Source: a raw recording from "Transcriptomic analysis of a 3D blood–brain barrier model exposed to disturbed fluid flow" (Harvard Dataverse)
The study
The authors build a human vessel model, a bifurcating channel lined with hCMEC/D3 brain endothelial cells within a collagen-based gel holding smooth muscle cells and astrocytes. They expose it to flow for 24 h and ask how flow regime and lumican, a matrix proteoglycan, relate to gene expression and barrier function.

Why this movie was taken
It is one of a set of permeability time-lapses, one per stage position (assay inferred from channel and timing). By file name, the endothelium has lumican siRNA knockdown and 10 µg/mL lumican was added to the gel. The live vessel is perfused with 4 kDa FITC-dextran at 10 µL/min. Grey = widefield dextran fluorescence; cells are unlabelled and out-of-focus light is included. 20 frames, about 30.3 s apart, 0 to about 576 s; 4.88 µm per pixel, field 3.3 mm wide. Binned 3x3, one fixed contrast, gamma 0.8. Field rotation, sliding and black borders are processing (registration) artefacts, not vessel motion. Delay from dye start, flow direction, which vessel, and whether the region had disturbed or fully developed flow are unknown.

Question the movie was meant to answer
How does dextran fluorescence inside and outside the lumen change over about 10 min of perfusion?

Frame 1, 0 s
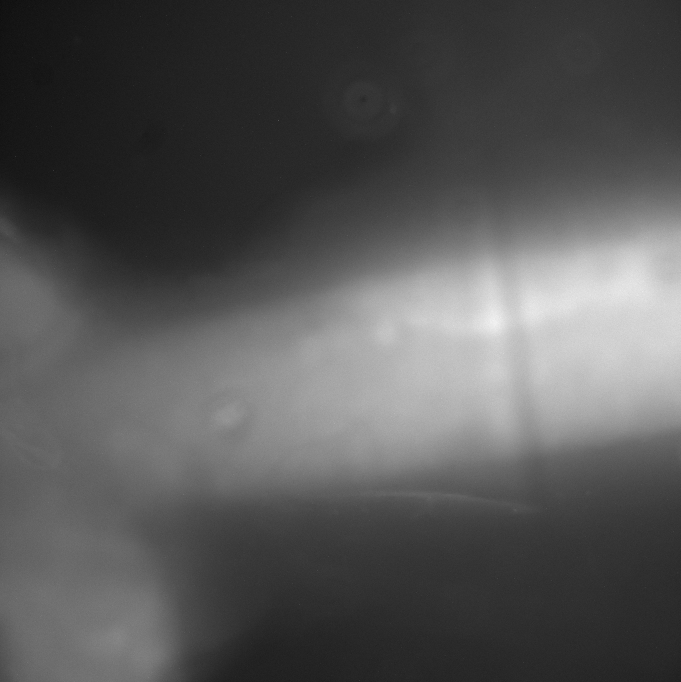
The system is an engineered human brain vessel: hCMEC/D3 endothelial cells line a branching channel in a collagen-based gel that houses smooth muscle cells and astrocytes. Tight and adherens junctions between endothelial cells normally restrict how fast small hydrophilic solutes pass between them, and signals from the surrounding cells and matrix can reinforce that seal. Here the endothelium's own lumican has been knocked down while lumican is supplied in the gel, so the assay asks how well this lining holds back 4 kDa dextran, a tracer small enough to reveal modest paracellular leak.

The lumen already carries tracer, so this is not a pre-dye baseline. Dextran fills a vessel segment roughly 0.9 mm wide that joins other lumen at what is probably the bifurcation. Its signal is strongest away from that junction and weaker toward it, which could mean incomplete filling, a different lumen depth or uneven illumination. The gel is much darker, darkest in the angle between the branches, so a steep lumen-to-gel difference exists to drive diffusion outward. A soft halo borders the wall, but out-of-focus lumen light could produce it as readily as early leakage. Individual cells and junctions are not visible; barrier function must be inferred from how the gel signal changes relative to the lumen.

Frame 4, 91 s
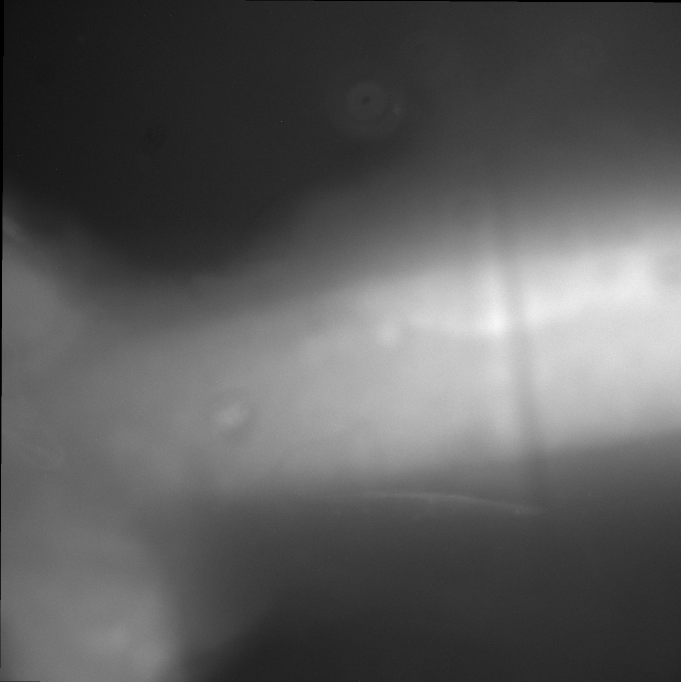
The vessel is still loading with tracer while the gel next to its wall gains signal faster in proportion. Over these 91 s the dextran signal in the lumen rises gradually by about 5–10%, including toward the junction, so perfusion is probably still replacing more dilute fluid, although dye gathering in gel above and below the lumen would add to the same signal. The source driving outward diffusion is therefore not yet constant.

Just outside the endothelium, the halo brightens by roughly 17–20% on both sides of the segment and reaches farther into the gel, while the gel deep in the angle between branches gains only about 4%. In solution 4 kDa dextran diffuses at about 135 µm²/s, and only slightly more slowly in cell-free collagen (PMC3842966), which allows 100–200 µm of spread in this time. A wall-hugging gain therefore fits early passage across the lining, probably between cells. Out-of-focus light from the lumen should grow only as much as the lumen does, so it probably explains part of this rise but not all of it. The halo follows the wall with no discrete plume, giving no sign of a large focal breach.

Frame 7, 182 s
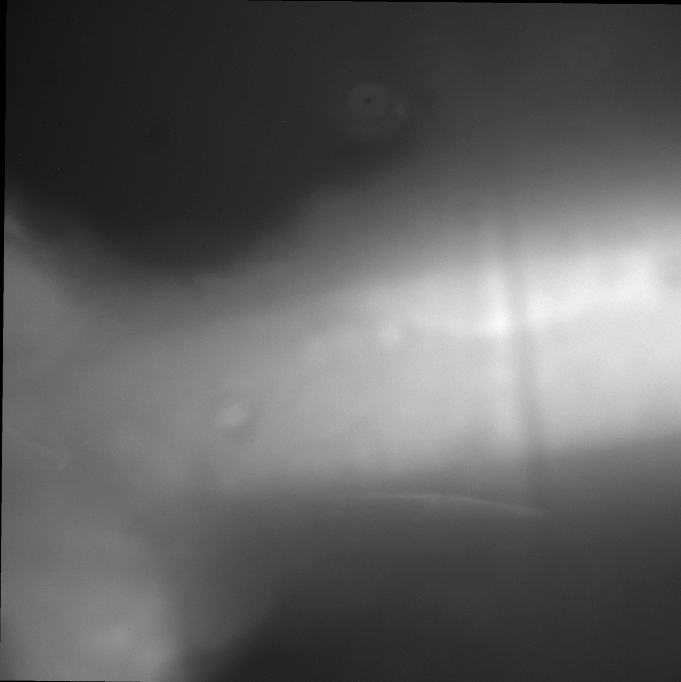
The vessel keeps gaining tracer at nearly the earlier pace, and the gel just outside the endothelium keeps outpacing it. From 91 to 182 s the lumen brightens by another 4–8%, so its supply is still rising rather than settled. The segment toward the junction gains by a similar fraction and stays dimmer, so lumen depth or illumination is a likelier cause of that gradient than a front of dye still filling the vessel.

The halo gains about 10–17% along both sides, and deep gel in the angle between branches only about 3%. Light scattered from the lumen should rise no faster than the lumen itself, so this favours dextran crossing the lining, probably between cells, and spreading through the collagen. The gain also reveals an irregular border between the brightening gel and the dark branch-angle region, lying a few hundred micrometres outside the wall. The halo remains broader on that side, which could reflect uneven leak or simply the shape of the wall and gel. No plume breaks from the wall, so any leak looks diffuse, and lumican's contribution cannot be judged from this vessel alone.

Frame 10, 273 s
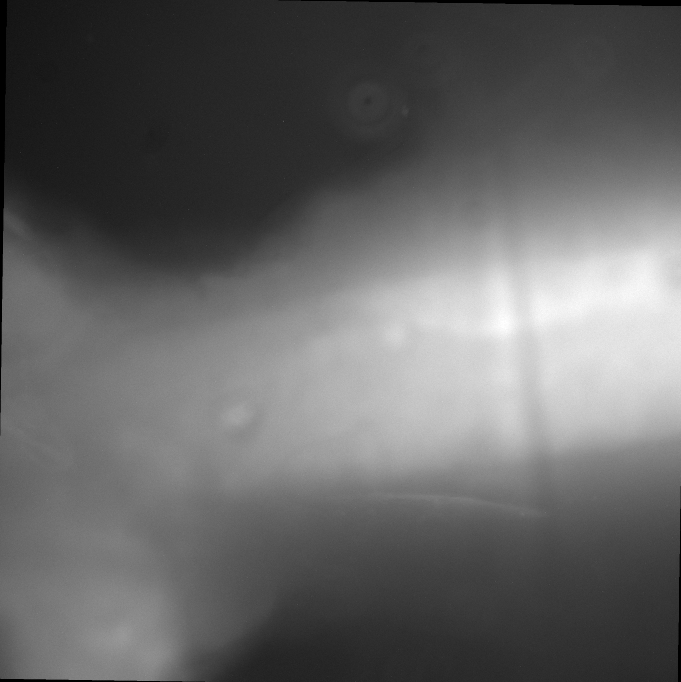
The vessel's tracer signal is still climbing steadily, and dextran keeps accumulating outside the wall faster in proportion. From 182 to 273 s the lumen rises another 4–6%, while gel beside it gains about 10–15%, on the broader side, beyond the opposite wall and near the junction alike. The gel's gain exceeds the lumen's again, so scattered lumen light explains it less well; dextran passing between endothelial cells and diffusing through collagen is the likelier cause, though neither route nor junctions are visible.

In the branch angle, the gel between the wall and the irregular border is filling, while the gel beyond that border gains only about 4–5%. The border itself stays in place, roughly 0.3–0.5 mm outside the wall, and becomes steadily more distinct as its inner side brightens. Free spread of 4 kDa dextran should soften or advance such an edge. Tracer is therefore probably reaching a fixed limit, such as a change in gel depth, a dense matrix edge or the end of a fluid-filled gap. The border's stability does not show that the endothelium is holding dextran back there, because dye is gathering between it and the wall. No focal breach is visible.

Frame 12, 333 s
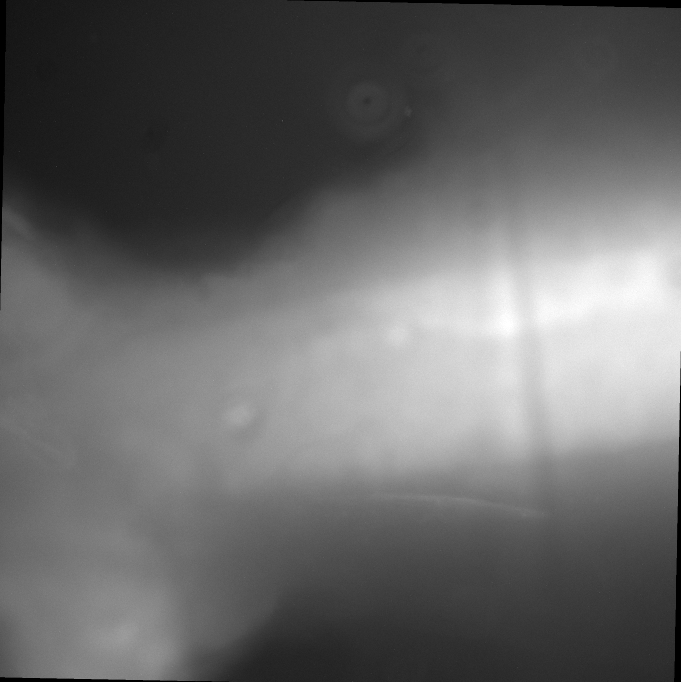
Dextran keeps accumulating both in the vessel and outside its lining between 273 and 333 s. The lumen gains about 3–4% and the gel beside it about 5–8%, each along the same smooth course as before, so this is a continuing rise rather than measurement scatter. The lumen's dimming toward the junction persists, again favouring fixed depth or illumination over incomplete filling.

In one minute, 4 kDa dextran could diffuse roughly 100 µm through loose collagen, yet the border with the dark gel in the branch angle neither advances nor softens. Its inner side brightens while the gel beyond changes by only about 3%, so contrast across it grows. Dye is probably filling a bounded space outside the wall, and the edge marks that boundary rather than the reach of diffusion or the tightness of the lining. The gel wedge beyond the opposite wall, next to the junction, brightens too. The thin curved structure there neither stands out more nor lengthens clearly, so it is more likely a fixed gel or wall feature than a leak path filling with dextran. No focal breach opens.

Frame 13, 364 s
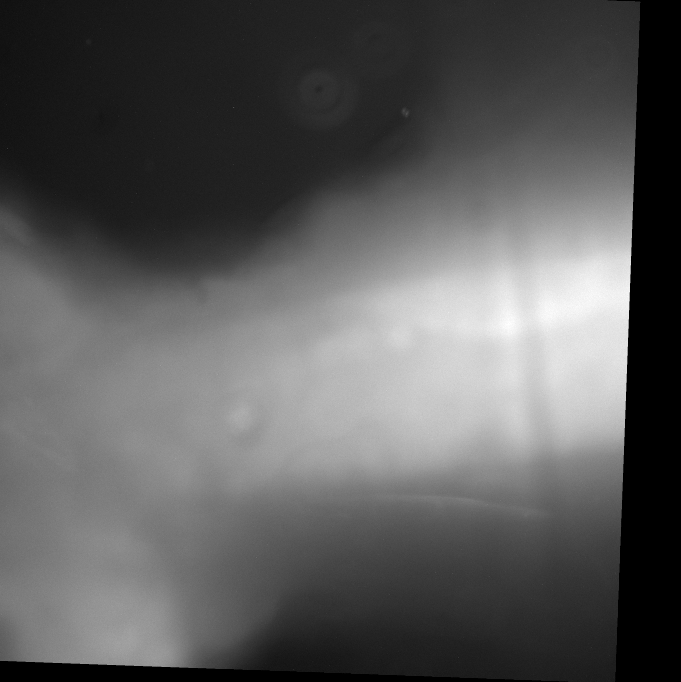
The vessel shows no interpretable change in dextran exchange over these 30 s, because the view moved by about a quarter of a millimetre relative to it. The lumen near the junction becomes about 7% brighter and the neighbouring branch about 11% brighter, while the brightest part of the segment loses about 5%. Perfusion could not rearrange a filled lumen like this in one step while gel far from any wall also changed. The shift fits a vessel moved through uneven illumination, and suggests that much of the persistent dimming toward the junction belongs to the light rather than to dextran.

The gel loses signal mainly where it is dark: about a fifth just beyond the opposite wall and deep in the branch angle, with almost no loss in the broad shoulder. Tracer cannot clear from collagen this fast beside a full lumen, so the lining has not resealed; background or focus has changed. The dark gel's border keeps its position but looks more distinct, partly for the same reason. The curved structure outside the opposite wall is unchanged, and no focal breach appears. The gradual gain in the gel before this step had a different course and pattern, so this drop does not overturn it, but brightness cannot be compared directly across the step.

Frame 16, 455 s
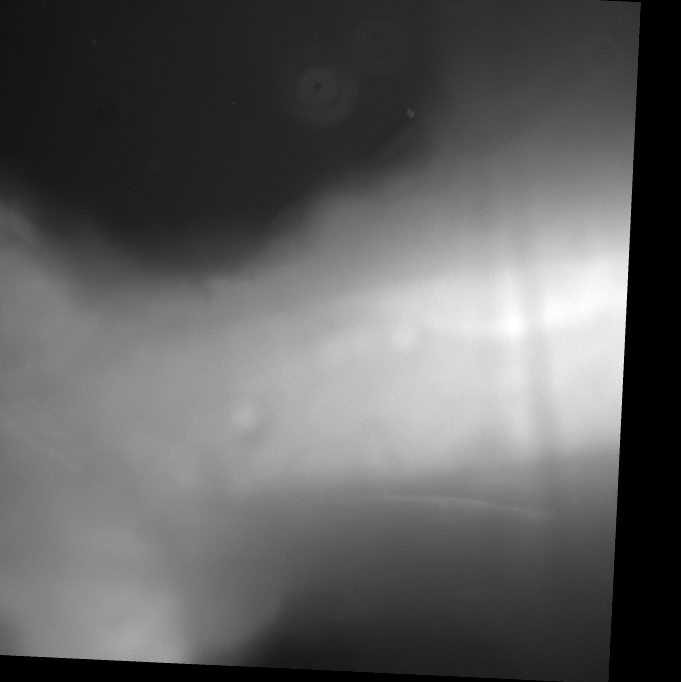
With the view steady again, the vessel and the gel around it resume their gradual gain in dextran. From 364 to 455 s the lumen rises about 5–7%, so it has not reached a plateau. The shoulder beside it gains about 7–14%, and the gel wedge beyond the opposite wall about 16%. The gel again gains more in proportion than the lumen, as it did before the view moved, which favours leak across the lining over light scattered from the lumen. The deep branch-angle gel now creeps upward too, by a small amount, so a slow rise in background may contribute.

The dark gel's border still holds its place while its inner side brightens. Over the whole 455 s, freely diffusing 4 kDa dextran could spread roughly 300 µm and would leave a smooth gradient, whereas this edge has stayed put and grown clearer. A fixed boundary, such as a change in gel depth, a dense matrix edge or a dye-excluding surface, probably sets it. It therefore says little about how tight the lining is. No plume appears, so a large focal breach remains unlikely.

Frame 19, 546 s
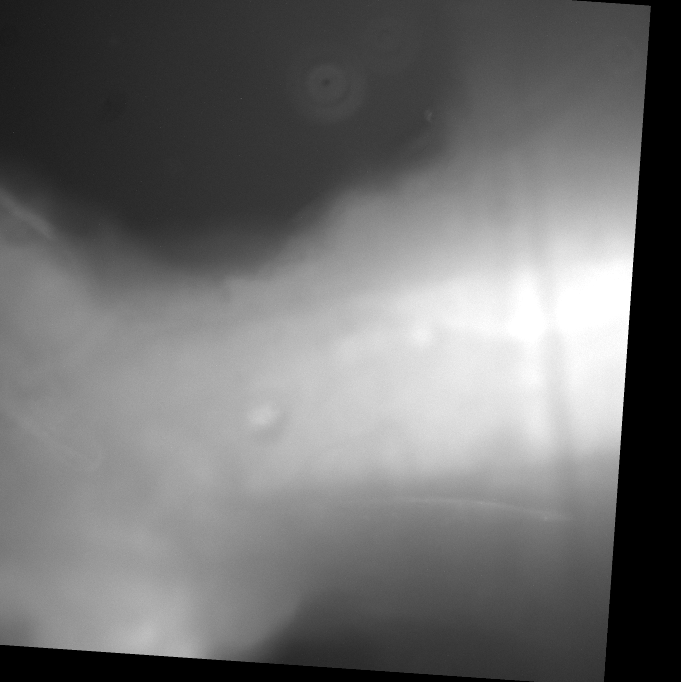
The vessel shows no convincing new leak at the largest change here: between 515 and 546 s, signal rises abruptly in the lumen, the halo and even the deep gel in the branch angle. Dextran leaving the lumen should reach gel beside the wall first, and in 30 s a 4 kDa tracer could diffuse only about 100 µm through loose collagen, yet gel several hundred micrometres from the wall brightens in the same step. The step adds a broadly similar amount of light everywhere and leaves the contrast across the dark gel's border almost unchanged, which fits added background light. Wall features of the neighbouring branch sharpen at the same moment, so a focus shift is probably involved too. The brightest lumen strip has reached the display limit, so that strip can no longer be compared reliably with the gel.

From 455 to 515 s, the lumen gains about 5–6% and the gel beside it about 7–15%, again the larger fraction. Deep branch-angle gel also rises by about a fifth from its low level, so background light is probably already creeping in and this gain is weaker evidence for leak than the earlier ones. The dark gel's border keeps its place and no plume leaves the wall, so a large breach of the endothelium remains unlikely.

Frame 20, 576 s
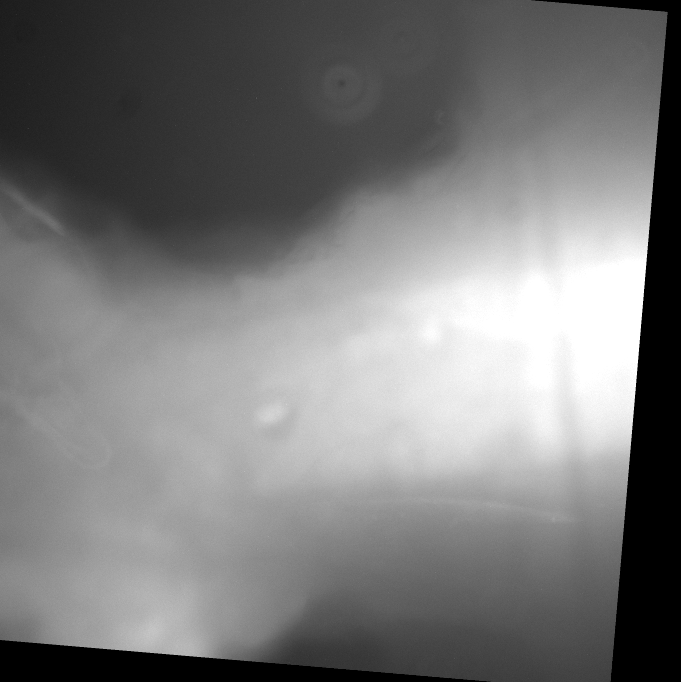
The vessel still shows no convincing increase in leak. From 546 to 576 s, signal rises again throughout the view: about 6% in the lumen, about 7–12% in the gel beside it and nearly a fifth in the deep branch-angle gel. Tracer spreading from the wall could not raise such distant gel in 30 s, so added background light is the likelier cause. The strip at the display limit widens, which marks where brightness passes the display ceiling, not a wider lumen or dextran crossing the wall. Wall outlines in the neighbouring branch sharpen further, and the dark gel's edge looks crisper, whereas diffusing tracer would blur it. A continuing focus shift, with stray or stronger light, is therefore likelier than a sudden surge in tracer supply or a barrier change.

Over the whole 576 s, dextran signal in the gel beside the vessel grows proportionally more than in the lumen, on both sides, while the border with the dark branch-angle gel stays in place and no plume forms. Slow, diffuse leak across the lining is the leading reading, with a fixed boundary outside the wall limiting where dye gathers; this vessel alone cannot show what lumican contributes.

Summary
HCMEC/D3 cells line a perfused channel and should slow 4 kDa dextran crossing between them into the collagen. At 0 s the lumen already holds tracer, with a steep drop in signal at its walls. Lumen signal then rises steadily, by about 17–31% to 333 s, without reaching a plateau.

The gel beside the vessel brightens much more in proportion than the lumen: by about 50–75% over the same 333 s, against about 15% in the deep branch-angle gel. It fills a broad shoulder up to an irregular border with the dark branch-angle region, and gel beyond the opposite wall brightens as well. That border stays in place and becomes clearer as its inner side fills. Dextran probably leaves the lumen diffusely, with no plume visible. Two abrupt steps are not barrier events. At 333–364 s the view moves by about a quarter of a millimetre, brightening the junction end and darkening distant gel; at 515–546 s light is added across the whole field. Two other stage positions in the same run shift at the same two steps, so the device or stage probably moved. Saturation also limits the last frames.

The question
Partly answered. Inside the lumen, signal rises at a nearly steady pace, by about 4–10% per 90 s, before the first step and again between the two steps. Outside, signal rises by about 10–21% per 90 s before the first step and spreads along both sides of the segment, shown best by 0, 91, 182, 273 and 333 s, before the view moves. The far dark region gains little then, so a uniform brightness increase cannot explain the spread, and scattered lumen light alone is unlikely to. Leak through the lining is the leading reading, but dye in a fluid layer outside the lumen or changing focus could contribute. The lumen's dimming toward the junction is probably largely uneven illumination: the lumen also brightens toward the same side of the field at two other positions and in another device. The 546 and 576 s frames cannot support a leak rate. One vessel, without a pre-dye baseline or control, cannot reveal lumican's effect.

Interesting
1. The brightening shoulder ends at an irregular border with the dark branch-angle region, roughly 0.3–0.5 mm outside the wall. It is fixed and steepens steadily, while 4 kDa dextran, diffusing at about 135 µm²/s in solution and slightly slower in collagen (PMC3842966), should leave a smooth, advancing gradient. Tracer may be meeting a dye-excluding structure, a dense matrix edge or the limit of a fluid-filled gap. The border is clear; its identity is uncertain. Confocal depth stacks with labelled collagen would test this.

2. The shoulder is broader and brighter toward the branch angle than beyond the opposite wall. The lining may leak unevenly there, although a sloping wall could look similar. The proportional gain is as large or larger in the opposite gel wedge by the junction, so brightness alone does not locate the leakier side. Confidence is low. Confocal dextran imaging followed by ZO-1 and VE-cadherin staining at the same sites would compare leak with junctions and lining gaps.

3. Two bright, rounded bodies keep their places relative to the segment despite perfusion. They could be cell clusters attached to the lining that bind or take up dextran, or trapped gel or debris. Their persistence is fairly clear; a cellular identity is a guess. Nuclear, CD31 and viability staining, plus dye washout, would distinguish these.

